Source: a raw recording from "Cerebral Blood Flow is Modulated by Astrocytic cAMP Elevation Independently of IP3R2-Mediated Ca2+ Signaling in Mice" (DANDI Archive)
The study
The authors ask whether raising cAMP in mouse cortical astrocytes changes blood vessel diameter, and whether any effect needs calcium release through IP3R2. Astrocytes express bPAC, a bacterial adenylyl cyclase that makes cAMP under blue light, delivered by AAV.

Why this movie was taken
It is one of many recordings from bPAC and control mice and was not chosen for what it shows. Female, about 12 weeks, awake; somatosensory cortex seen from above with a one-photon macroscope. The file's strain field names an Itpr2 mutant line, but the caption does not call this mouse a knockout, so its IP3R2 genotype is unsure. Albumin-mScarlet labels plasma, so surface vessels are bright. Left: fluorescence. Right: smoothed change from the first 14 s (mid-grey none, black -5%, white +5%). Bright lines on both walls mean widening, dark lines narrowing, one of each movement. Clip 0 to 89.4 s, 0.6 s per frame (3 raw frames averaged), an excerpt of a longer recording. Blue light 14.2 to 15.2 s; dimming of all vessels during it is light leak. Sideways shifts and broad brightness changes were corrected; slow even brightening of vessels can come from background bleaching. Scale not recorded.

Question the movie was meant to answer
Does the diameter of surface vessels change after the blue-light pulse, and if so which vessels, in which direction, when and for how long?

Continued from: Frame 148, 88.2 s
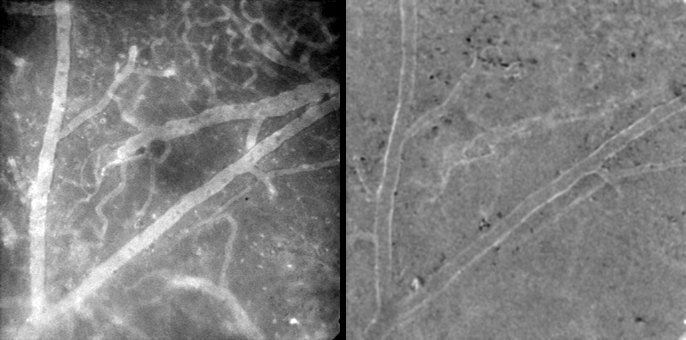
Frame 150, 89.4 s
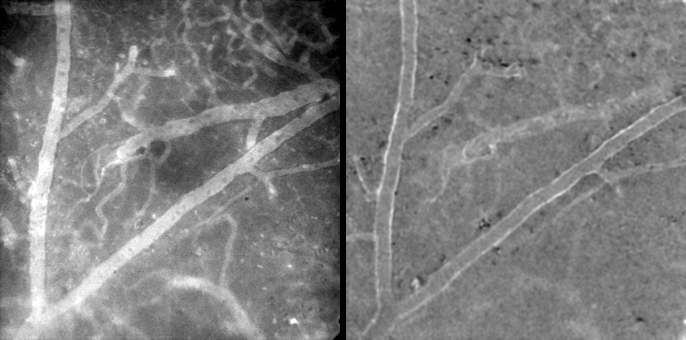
Both probable arterioles keep widening, and the clip ends with the vessels about 11% above their pre-pulse calibre, about 74 s after the light went off. The paired wall lines persist through 88.8 s and are stronger and more continuous by 89.4 s, tracing both side branches of the first vessel and those of the second. Three frames of steady strengthening favour a real loss of smooth muscle tone over the focus shift I allowed at 88.2 s, but how long it lasts is unknown.

The probable vein's lumen brightens diffusely as its margin lines blur, and its width stays at baseline, so more labelled plasma fits better than venous widening.

Overall, the arterioles and their branches dilate repeatedly from the pulse onward, for about 1 to 10 s at a time, and often recover only partly, so their average calibre after the pulse is about 7% above that before it. The swings are larger than those before the light. A slow effect of bPAC-driven cAMP could do this, but so could vasomotion or drifting arousal. One trial, of uncertain IP3R2 genotype, cannot separate them.

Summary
Smooth muscle tone sets the calibre of the two probable arterioles and their side branches. Astrocytes, unlabelled here, could alter that tone when bPAC makes cAMP. Before the light, both vessels already swung together by about 5% either way (narrow at 1.8, 4.2, 6.6 and 8.4 s; wide at 3.0, 9.6 and 12.6 s). They widened further during the pulse, peaked about 12% above the pre-pulse average at 15.6 s and had closed again by 18.0 s. Irregular dilations followed, the main ones around 20, 22 to 28, 30.6, 32 to 37, 42, 46 to 57, 60, 62 to 71, 73, 75.6, 79 to 82 and 84 s. The largest, at 52 to 56 s, reached about 16%. Calibre fell to or slightly below baseline only briefly, at 18, 29.4, 38.4, 58.8 and 85 to 87 s, so the average after the pulse was about 7% above that before it. A last dilation was still growing at 89.4 s. The probable vein kept its width; its lumen changed in brightness, probably from changing plasma content.

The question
The movie answers this partly. After the pulse, both probable arterioles and several side branches widen, as repeated swings of about 1 to 10 s on a raised average calibre, up to the end of the clip. The frames at 15.6, 25.8, 52.2 and 89.4 s show this best; 18.0, 29.4 and 58.8 s show recovery. The vein's width does not change measurably. The cause is not settled. The first, brief dilation is poor evidence for bPAC: swings preceded the light, and a control mouse also dilated by about 3% at the pulse. The raised average is the better candidate, since that control's arterioles stayed near baseline on average (about 0.5% up). But one control trial is little, it too had spontaneous dilations, and among bPAC mice one showed a slow dilation while another narrowed slightly. Late timing does not exclude cAMP, because its target kinase can stay active for minutes in neurons [PMC8522238]. Vasomotion or drifting arousal remains possible. One trial of uncertain genotype says nothing about IP3R2, and micrometre changes cannot be given without a scale.

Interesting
1. Both arterioles dilate almost as one, with no delay at 0.6 s resolution and nearly identical traces. A shared neural or arousal drive, or fast spread along endothelium (the two vessels meet), could explain this. I am sure of the synchrony, not of its cause. Faster imaging at several sites, with pupil and movement recording, would separate simultaneous drive from conduction.

2. The first dilation starts with the light and falls 3 s after a peak that itself fell 3 s after another. It may be the next beat of an ongoing rhythm, enlarged by arousal or by direct relaxation of smooth muscle by blue light, which occurs in mice without light-sensitive proteins [PMC5290324]. Confidence is low from one pulse. Repeated pulses at random times in bPAC and control mice, with an astrocytic cAMP sensor, would separate this from the slower rise.

3. The vein's lumen brightens about 0.6 to 1.2 s after each arteriolar dilation, before and after the pulse, while its width stays constant. Blood richer in labelled plasma arriving after flow rises is plausible, and the delay argues against a shared focus shift. Separately, its end near one arteriole flips between bright and dark up to about 19 s, fitting uneven mixing where a winding tributary joins. Confidence is fairly high for the delay, moderate for mixing, low for the mechanism. Labelled red cells with line scans of flow would test both.

